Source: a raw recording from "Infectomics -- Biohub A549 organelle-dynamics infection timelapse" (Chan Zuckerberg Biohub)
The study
Live A549 human lung adenocarcinoma cells carrying fluorescent reporters were imaged in 3D over time on Mantis, a combined label-free and light-sheet fluorescence microscope, in three conditions: uninfected, dengue virus (MOI 5) and Zika virus (MOI 5), with 81 fields each.

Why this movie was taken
It is one of many fields of the uninfected control (no virus or vehicle added), collected for comparison with the infected wells; it was not chosen for what it shows and may be uneventful. Left panel: fluorescence, green = CAAX-mScarlet (plasma membrane), magenta = H2B-IFP (nucleus). Right panel: label-free phase of the same field, one plane. There are 11 frames, 120 min apart, from 5 h to 25 h after the other wells were infected (taking the archive's 'hours post perturbation' as the first frame); 0.260 µm per pixel. Fluorescence is a projection that may not span the cells' whole depth, shown at fixed contrast with gamma 0.7; the brightest parts can saturate. There is no added correction for bleaching, drift or focus. No channel reports infection. Fields of one well can overlap, so they are not independent replicates.

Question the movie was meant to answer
How do the membranes, nuclei and phase appearance of uninfected A549 cells behave over these 20 h, as a baseline for the infected wells?

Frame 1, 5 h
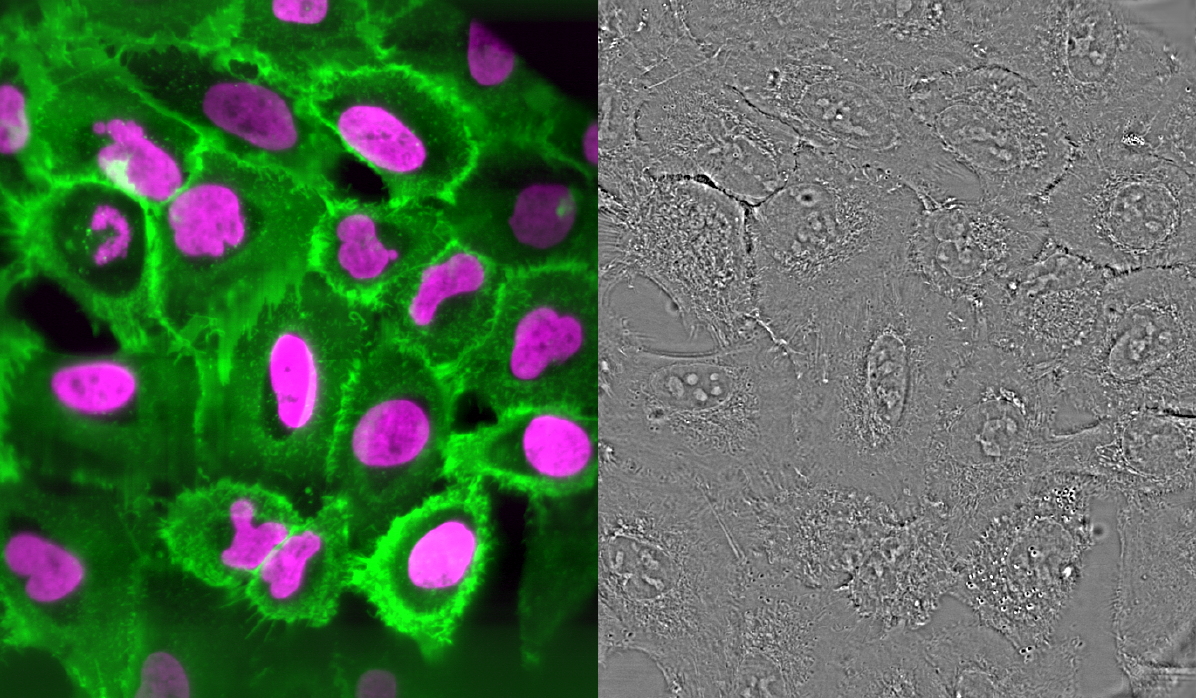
These A549 cells are a lung adenocarcinoma line derived from type II-like alveolar epithelium, and they grow as a flat, motile, proliferating sheet. The prenylated CAAX-mScarlet anchors mainly in the plasma membrane and marks borders, protrusions and some internal membrane. H2B-IFP sits in nucleosomes, so it reports nuclear shape, chromatin packing and division. Phase adds nucleoli, granules and vesicles without a label. Dengue and Zika replicate on remodelled ER in the cytoplasm; this well has no virus, so it shows what growth, crowding and imaging alone do.

At 5 h the sheet is nearly confluent and healthy overall: cells are spread and touching, with a few bare gaps, and membranes bristle with fine protrusions where neighbours meet. Most nuclei are in interphase, with visible nucleoli, but their shapes range from smooth ovals to lobed forms, so irregular nuclei already belong to the uninfected baseline. Two lobed nuclei face each other across a shared membrane, probably daughters of a recent division. One cell at upper left is probably in prometaphase: its H2B forms a C-shaped mass with a ragged, finger-like edge, as chromosome arms would, and phase shows neither a nuclear outline nor nucleoli there. The few specks beside the mass are CAAX-positive vesicles, not stray chromatin. A damaged nucleus remains the alternative, which later frames should decide. Another cell, strongly CAAX-labelled beside the right-hand gap, carries many refractile vesicles, possibly lipid droplets or lamellar-body-like organelles.

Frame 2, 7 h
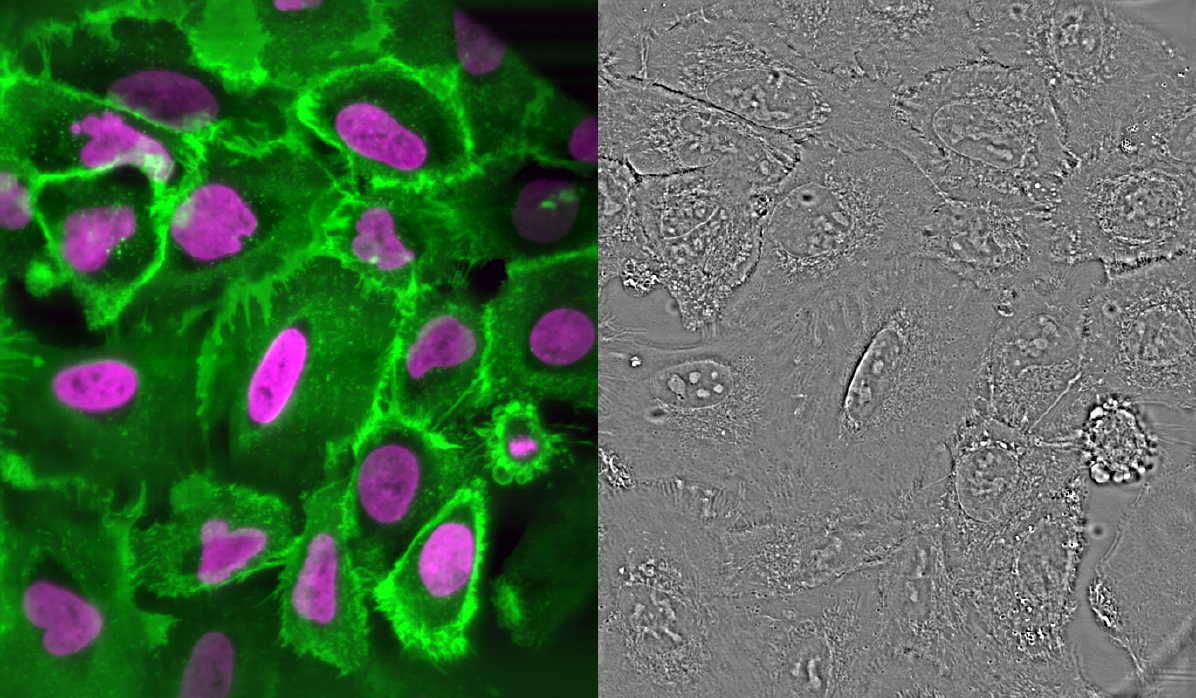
The sheet keeps remodelling, and one cell has rounded up, probably to divide. The strongly H2B-positive cell that was spread beside the right-hand gap is probably the one now contracted into a blebbing body about 19 µm across, still tethered to the substrate or its neighbours by thin membrane fibres. Its chromatin is condensed into a bar about 7 µm long with a ragged, finger-like edge, as expected of chromosome arms in metaphase or anaphase. Cortical tension rounds dividing cells, and blebs can appear at anaphase as the cortex relaxes at the poles. The bar is small for a full metaphase plate, but the shallow projection may cut through a taller cell. Early apoptosis, in which actomyosin also drives blebbing, is the less likely reading.

The presumed daughter pair has moved apart and spread into separate cells, consistent with recovery after division. The upper-left cell that looked prometaphase has left mitosis without an obvious second cell: phase now shows two nuclear outlines pressed together, with nucleoli, inside a single CAAX boundary. This suggests failed cytokinesis or an otherwise incomplete mitosis, although a cell that was already multilobed cannot be excluded. A lobed nucleus near the gap appears rounder, suggesting some nuclear irregularity is reversible.

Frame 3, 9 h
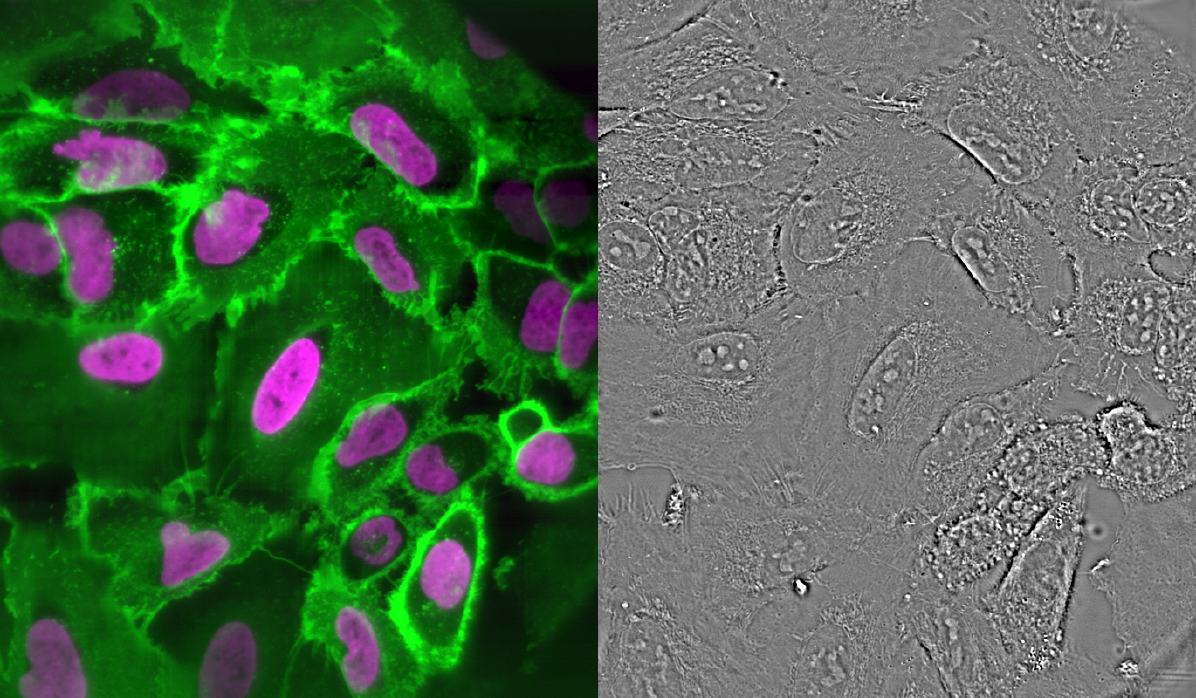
The sheet is proliferating: along its right side, two places that held one nucleus each at 7 h now hold two smaller nuclei separated by a CAAX-positive border, each with nucleoli in phase. These are probably daughters past cytokinesis. Mitosis usually takes about an hour, so it could fit between frames. Two small, granular neighbours near the right-hand gap may be a third pair, though migration makes their lineage less certain.

The blebbing cell's position is now occupied by a cell with an evenly labelled, round nucleus. If it is the same cell, its chromatin has decondensed and early apoptosis is unlikely; mitotic exit fits better. The adjoining membrane ring lacks visible H2B, so it may be a large bleb rather than a second daughter.

The left-hand gap has been covered by spreading cells while another opens below it, so the sheet is rearranging. One lobed central nucleus has become smooth and elongated, but the heart-shaped one persists, so only some irregularity is reversible.

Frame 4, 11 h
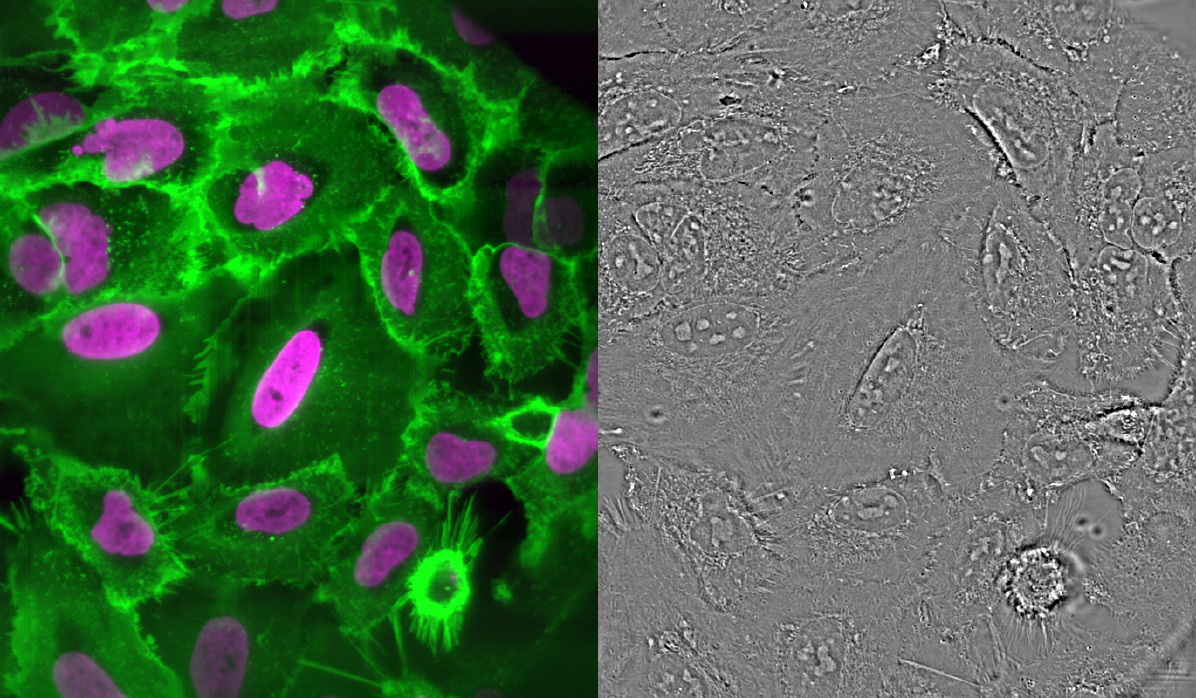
The sheet stays motile, and another cell has now rounded up beside the right-hand gap, probably to enter mitosis. It has withdrawn its spread edges and left a halo of CAAX-positive retraction fibres. By position it is the strongly CAAX-labelled, elongated cell seen there at 9 h, which is also the cell that has carried the refractile vesicles since 5 h. Mitosis fits the rounding and fibres. The body is about 13 to 16 µm across and granular, and its H2B is limited to a few faint specks along one side, probably because the chromosomes have risen out of the projected depth; shrinkage and death remain possible.

The cell with the heart-shaped nucleus has probably crawled toward the gap at left, about 19 µm in 2 h, and its nucleus remains lobed. The slender cell right of centre has turned and spread, its nucleus realigning with it.

The H2B-free membrane ring persists, so my large-bleb reading weakens: ordinary blebs retract within minutes. It may be a vacuole or a small opening between cells.

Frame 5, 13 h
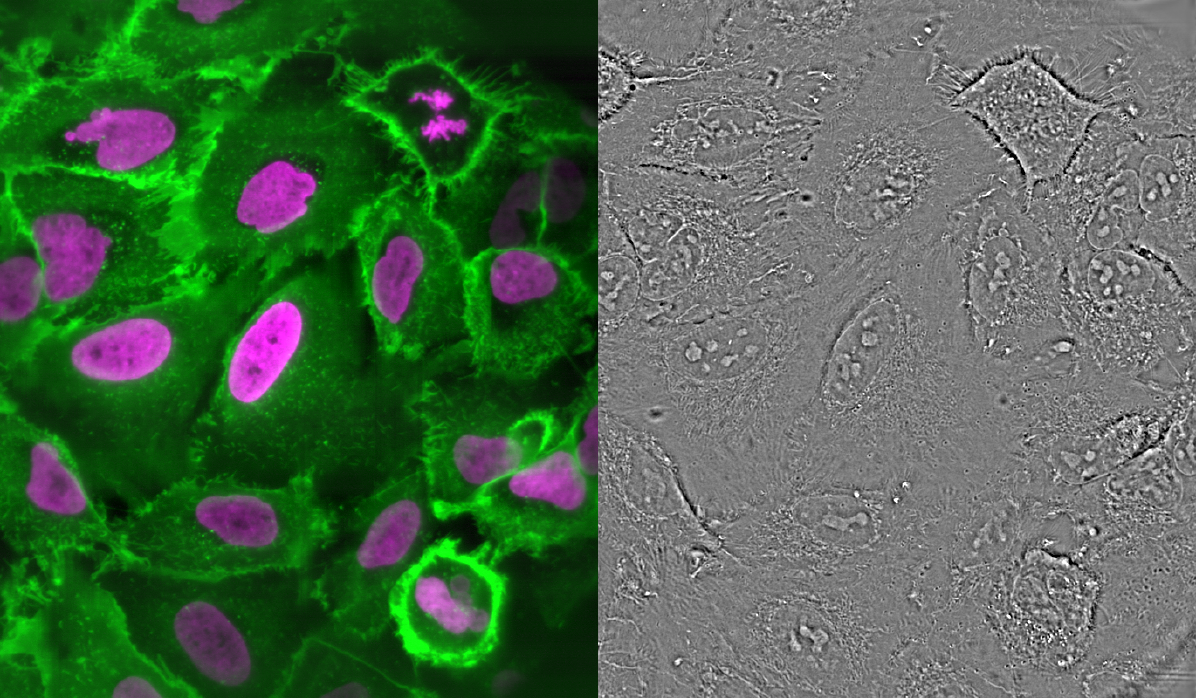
The sheet is still proliferating: the upper-right cell, whose elongated nucleus was intact at 11 h, has entered mitosis. Its H2B is condensed into two ragged masses about 7.5 µm apart, and phase no longer shows nucleoli or a nuclear outline. This is probably early anaphase, though prometaphase with unaligned chromosomes would also fit because the masses are uneven and no furrow is visible. The cell has pulled in its edges but remains angular, held by retraction fibres that probably mark its old adhesions and may guide its respreading.

The rounded cell beside the right-hand gap has widened to roughly 23 µm and lost most of its long fibres. It now contains a lobed H2B mass with paler round bodies beside it, so terminal shrinkage at 11 h looks less likely. It may be leaving an abnormal mitosis with a lobed or micronucleated nucleus, since no clear sister is visible, but delayed death remains possible.

Elsewhere, interphase cells keep their nucleoli while the sheet stays motile: the cell with the heart-shaped nucleus has moved about another 21 µm toward the left edge.

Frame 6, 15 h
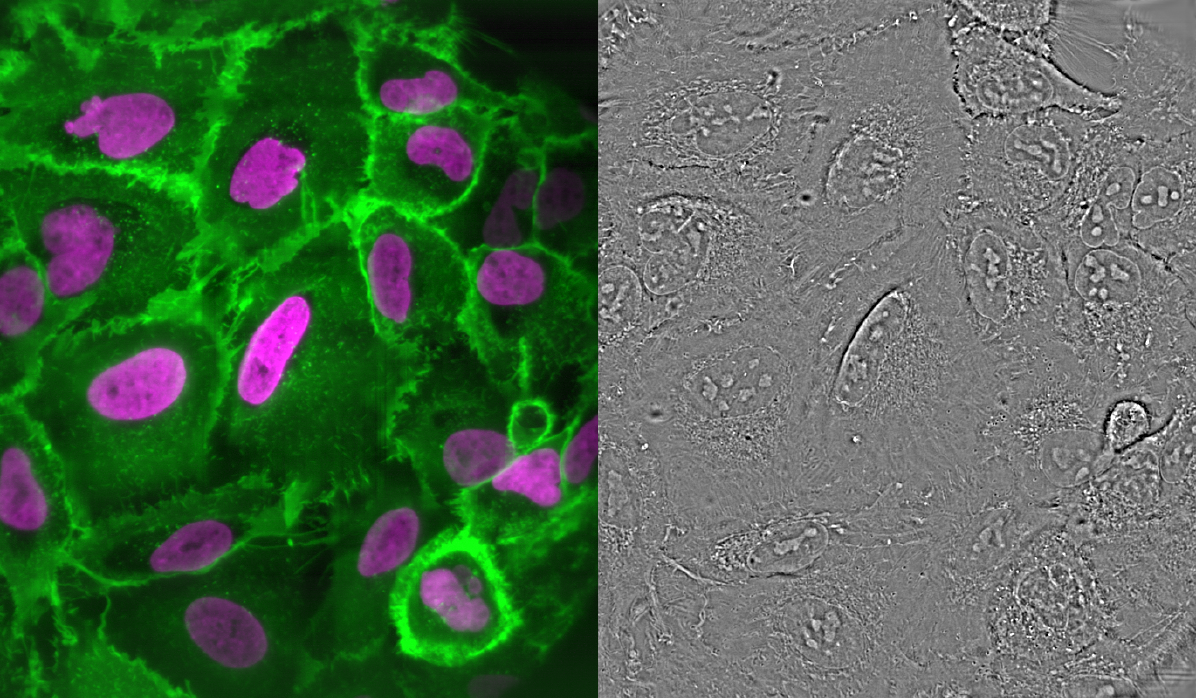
The upper-right cell has completed its division. Its condensed chromatin is now two decondensed, curved nuclei, with nucleoli in phase and a CAAX-positive border between them. The daughters lie along the axis on which the chromatin masses were separating, which supports anaphase over prometaphase at 13 h. Within 2 h they have rebuilt nuclei and largely respread into the old footprint. Their bent nuclei suggest that some irregularity is simply recent mitotic exit. The notched nucleus at left is more lasting: phase still shows two joined nuclear outlines in one cell, the probable legacy of its incomplete mitosis. The budded nucleus above it also persists, perhaps reflecting a lamina or chromatin defect.

The rounded cell at lower right still holds a lobed nucleus and appears lower in phase, with no fragmentation, so delayed death becomes less likely. Its respreading is much slower than that of the new daughters. The H2B-free ring now outlines a rounded, refractile body in phase, so it is probably an anucleate bleb or fragment rather than an opening.

Central cells have closed a seam with overlapping, ruffled membrane, while the cell below them has narrowed and crawled left, trailing retraction fibres.

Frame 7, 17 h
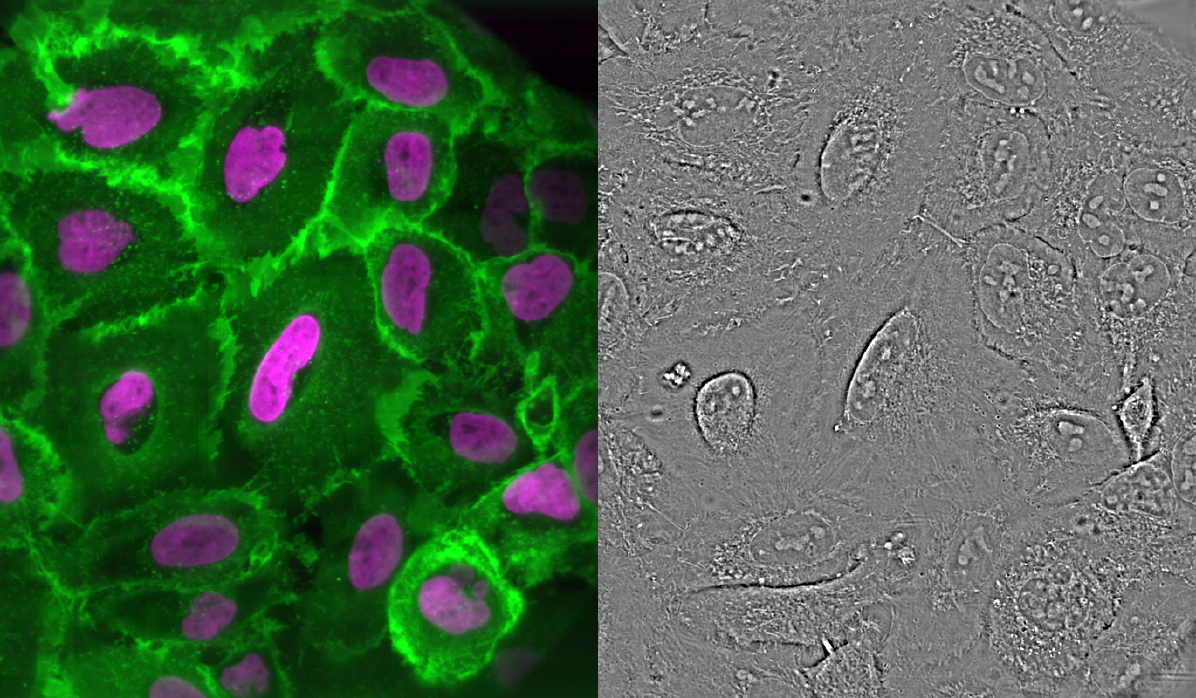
Nuclear shape changes quickly here while the cells stay spread. Just left of centre, the large oval nucleus has contracted in plan: its H2B outline was about 26 µm long at 15 h and is about 20 µm now, with its area falling from roughly 340 to 140 µm², and phase shows a sharply refractile edge. H2B fills only part of the phase outline, which still contains nucleoli. The nucleus has probably become taller, perhaps as actin tension over it relaxed, leaving part outside the projected depth. Its smooth chromatin and the flat cell argue against mitosis, though early damage remains possible. The two-lobed nucleus above it is also more compact, with a similarly dark edge, so neighbouring nuclei may be responding to a shared mechanical change.

Near the bottom, two small nuclei replace one larger one, probably daughters of a division between frames, although a neighbour could have migrated in. The upper-right daughters' nuclei have straightened, supporting recovery from mitotic exit.

The rounded lower-right cell still respreads slowly around its lobed nucleus. The anucleate ring is now pulled into a spindle, so it is probably a tethered fragment under tension.

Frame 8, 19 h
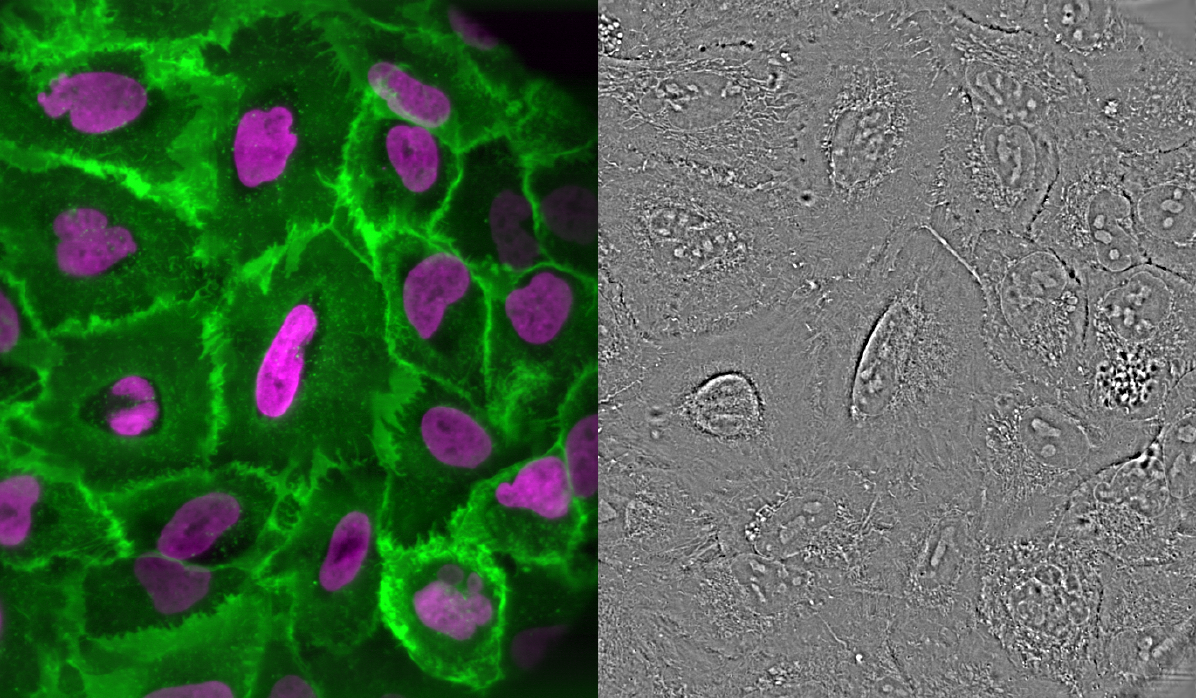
The compact nucleus left of centre is probably folding in on itself. H2B now forms two unequal lobes across a dark cleft containing a few CAAX-positive puncta, and phase shows lines like wrinkles inside a refractile, still more compact outline. Its cell stays flat, with no chromosome-like condensation or furrow, so this is unlikely to be anaphase. A slackened nuclear envelope could buckle this way, which adds folding to my 17 h idea that part simply lay out of view; early damage is still possible.

The rounded lower-right cell keeps a main nucleus with paler round H2B bodies, now more distinct, supporting micronucleation after an abnormal mitosis. The tethered spindle-shaped fragment is no longer recognisable; a compact vesicle cluster lies nearby, perhaps its remains taken up by a neighbour.

Near the bottom, one presumed daughter's nucleus has enlarged and moved against the cell above, while a broad, fringed membrane sheet spreads below, closing space as the daughters separate.

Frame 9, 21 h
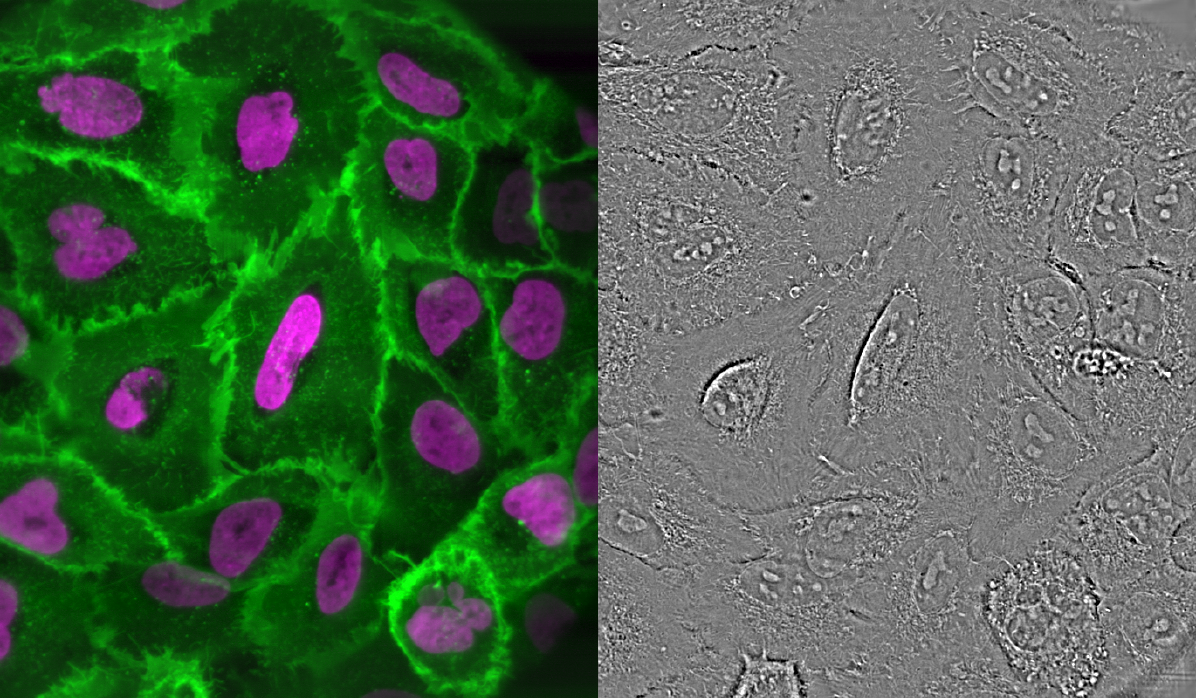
The nucleus left of centre is reshaping rather than dividing. The cleft that separated its two H2B lobes at 19 h is reduced to a notch. H2B fills one side of a single, slightly longer outline and fades toward the other, where dark creases remain, and phase no longer shows the wrinkle lines. The fold is therefore rearranging and partly relaxing, and partial sampling of a tall, tilted nucleus adds to the uneven H2B; nucleoli are still visible, which argues against lasting damage. In endothelial cells, nuclei that round up as actin networks are disrupted wrinkle without losing volume [PMC12910434], so a slackened envelope is plausible here.

At the bottom edge, a cell has pulled in to an angular, refractile body with strong CAAX and fibres at its corners. This could be early mitotic rounding or retraction; its chromatin is not visible here.

The micronucleated lower-right cell has stopped respreading: it has narrowed from about 28 µm at 17 h to about 24 µm and is sharply bounded in phase, with several H2B bodies beside the lobed nucleus. It persists without fragmenting, but stress or slow death remains possible. The vesicle cluster has shrunk and flattened between neighbours, consistent with compression or breakdown.

